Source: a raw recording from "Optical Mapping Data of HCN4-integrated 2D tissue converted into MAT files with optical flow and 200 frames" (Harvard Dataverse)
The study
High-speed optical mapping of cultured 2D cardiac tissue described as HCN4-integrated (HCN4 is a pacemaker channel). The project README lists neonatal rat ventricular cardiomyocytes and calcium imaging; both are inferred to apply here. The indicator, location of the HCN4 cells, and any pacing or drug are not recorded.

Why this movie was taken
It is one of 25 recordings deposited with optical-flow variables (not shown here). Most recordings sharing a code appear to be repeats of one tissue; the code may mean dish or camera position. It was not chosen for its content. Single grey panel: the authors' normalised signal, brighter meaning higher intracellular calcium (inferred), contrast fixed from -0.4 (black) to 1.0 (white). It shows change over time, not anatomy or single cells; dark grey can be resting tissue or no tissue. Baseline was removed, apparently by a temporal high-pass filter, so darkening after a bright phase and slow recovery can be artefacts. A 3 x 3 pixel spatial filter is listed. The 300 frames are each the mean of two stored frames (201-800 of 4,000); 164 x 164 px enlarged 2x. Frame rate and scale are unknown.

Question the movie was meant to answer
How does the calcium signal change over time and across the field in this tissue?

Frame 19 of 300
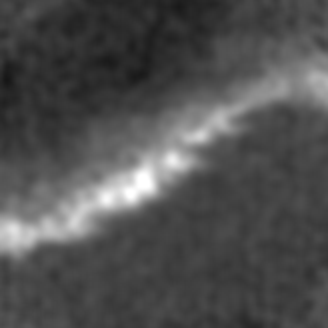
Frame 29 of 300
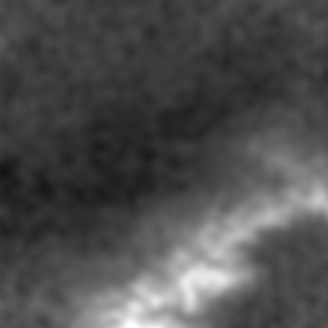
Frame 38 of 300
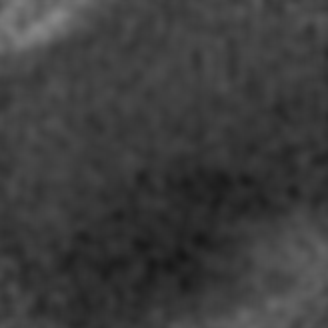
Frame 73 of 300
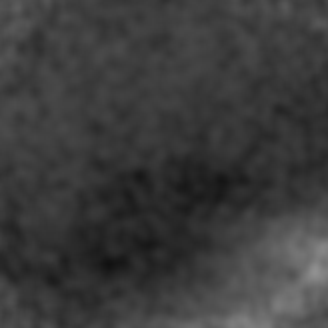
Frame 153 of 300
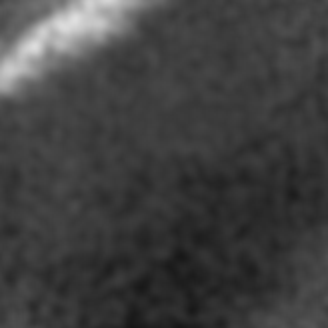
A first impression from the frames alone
The late pocket is the end of a longer corridor where the wave is thin, dim and behind. Before the pocket is enclosed, the front already has a thin, dim segment leading to it, with a step where the brighter mid-field part has moved ahead (frames 19, 94, 171, 206 and clearest in 60 and 248). If calcium stays high for a similar time everywhere, a spatially thin band means slow local conduction. The lag therefore seems to begin upstream of where the two arms meet, so a collision of arms alone may not explain it. Inference: a strip of weaker coupling, lower cell density or fibres running across the direction of travel feeds into the pocket. This partly qualifies the summary's geometric reading. A curved front viewed at one moment can also look thin, so a map is needed.

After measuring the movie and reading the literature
Slow lines in heart-cell sheet depend on direction
In one sheet of cultured heart cells the calcium wave is held up at a few thin lines before it reaches a late pocket in all 23 beats that take the usual route, but in the only two beats arriving from another side the two strongest lines are gone, the others are weaker, and different lines appear.

First, what is missing: no staining, no paced change of direction, probably one tissue, and only two beats on a clearly different route, both before the usual one. What the lines are made of is untested.

The first reader saw the calcium wave become thin, dim and late on its way to a late pocket, and suspected a fixed strip of poor conduction. The appearance is real, though thinness is clear in frames 60, 171 and 248 and not in 19, 94 or 206. Activation maps show the front held at a few narrow, nearly parallel lines with quick tissue between them. In 23 of 23 beats on the usual route, over four recordings, the lines conduct at 0.43-0.53 frames per pixel against 0.18-0.21 around them. At the y=54 line activation jumps about four frames within four pixels, and the trace has a shoulder or two humps, as expected if a pixel blends two sides firing at different times (inference). The lag does build up before the two arms meet, and uniform media cannot make such slow lines. But it is a row of steps, not a continuous slow corridor, and the dimness is mostly a static pattern. Further smoothing or time averaging does not create or remove the lines.

Recording 1230 is the test. Its first two beats head at 117-123 degrees, not 56-60. In them the same pixels conduct at 0.23-0.24; the third beat, at 70 degrees, is intermediate at 0.37; beats 4-8 show the lines at 0.45-0.49. The two largest lines fall to background, while three smaller ones stay moderately slow (0.25-0.32). Other lines, tilted the opposite way, appear in both of these beats. They overlap the usual set at the level of chance. The beat-interval range in which the usual lines are seen (36 to 59 frames) brackets these beats, so rate alone is unlikely. A change of tissue state with time is not excluded.

The reader's refutation condition, a strip that moves with the route, is thus largely met for a fixed corridor, while lag upstream of the collision is supported. Fixed structure also exists: a band in the left field is slow on both routes (r 0.71). The best account is direction-dependent delay in an unevenly anisotropic sheet, with a fast axis near horizontal and a ratio near two. A simple version, one speed map with that anisotropy, does not transfer between routes here.

The principle is known: anisotropic boundaries delay broadside fronts more than oblique ones (PMC4629901), and sparse side links give steps (PMC6131618). The record reports nothing on this. What is left is a clear natural example.

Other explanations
A. Fixed strip of weak coupling, low density or scar, slow whatever the direction. For: same-route reproducibility (r 0.94-0.98); static dimness; three smaller lines stay moderately slow. Against: the two largest lines reach background slowness in 2/2 other-route beats. As sole cause, 10%.
B. Fixed clefts or fibre boundaries that delay only a broadside front. A structural version of the best explanation, not separable without staining, and included in the 65%. The first reader's 'fibres across the direction of travel' falls here.
C. Geometry or collision of arms alone. Against: steps precede the meeting, and uniform media with the observed edge times give 95th-percentile slowness 0.18/0.23, observed 0.58. 7%.
D. Imaging artefact: smoothing, normalisation, averaging, blur. Against: checks as above, and the same pipeline shows the lines weak in 2 beats of 1230. 3%.
E. Change of tissue state with time in 1230 (after a pause, temperature, drug) rather than direction. Rate alone is bracketed, but order is not controlled. For: beats 1-2 follow a longer gap and lines emerge in sequence. Against: a state change would not obviously create oppositely tilted lines, and the change follows the angle, including the intermediate beat. 15%.

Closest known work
Nearest opened: PMC4629901 (passages read), simulations of block at a fibre-orientation boundary. Block is unidirectional and eases at oblique incidence; it cites the authors' earlier neonatal rat culture experiment (not opened). Same: delay depends on incidence angle. Differs: designed boundary, full block; here short natural lines, delay only. Left as new: a natural example where the set of delay lines in one patch changes with route.
PMC6131618 (passages read): simulated strands with sparse side-to-side links give a long transverse delay, then near-simultaneous activation of the next strand. Differs: atrial simulation, no route change in one sheet.
PMC6062105 (passages read): patterned monolayers of engineered excitable cells; branching slows and collision speeds the front. Differs: patterned obstacles.
PMC11122149 (passages read): pig hearts; pacing site changes conduction speed. Differs: scale, no fine lines.
PMC4217357 (passages read): review of non-uniform anisotropy.
PMC10062298 and PMC7074567: seen in results only, not opened.

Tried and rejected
One scalar speed map plus one global anisotropy for both routes: best local correlation 0.28, ceiling 0.93; forward eikonal prediction also fails locally. Uniform media (its other runs returned NaN from missing values and were repeated). Rate. Spatial smoothing and time averaging. Row-averaged horizontal lanes fit the left field better than the right. Step time as a direction-free measure: rejected, partly geometric. Exclusive line sets: rejected, overlap is at chance. Positive control: the method finds the lines in 1230 beats 4-8 and the other set in beats 1-2.

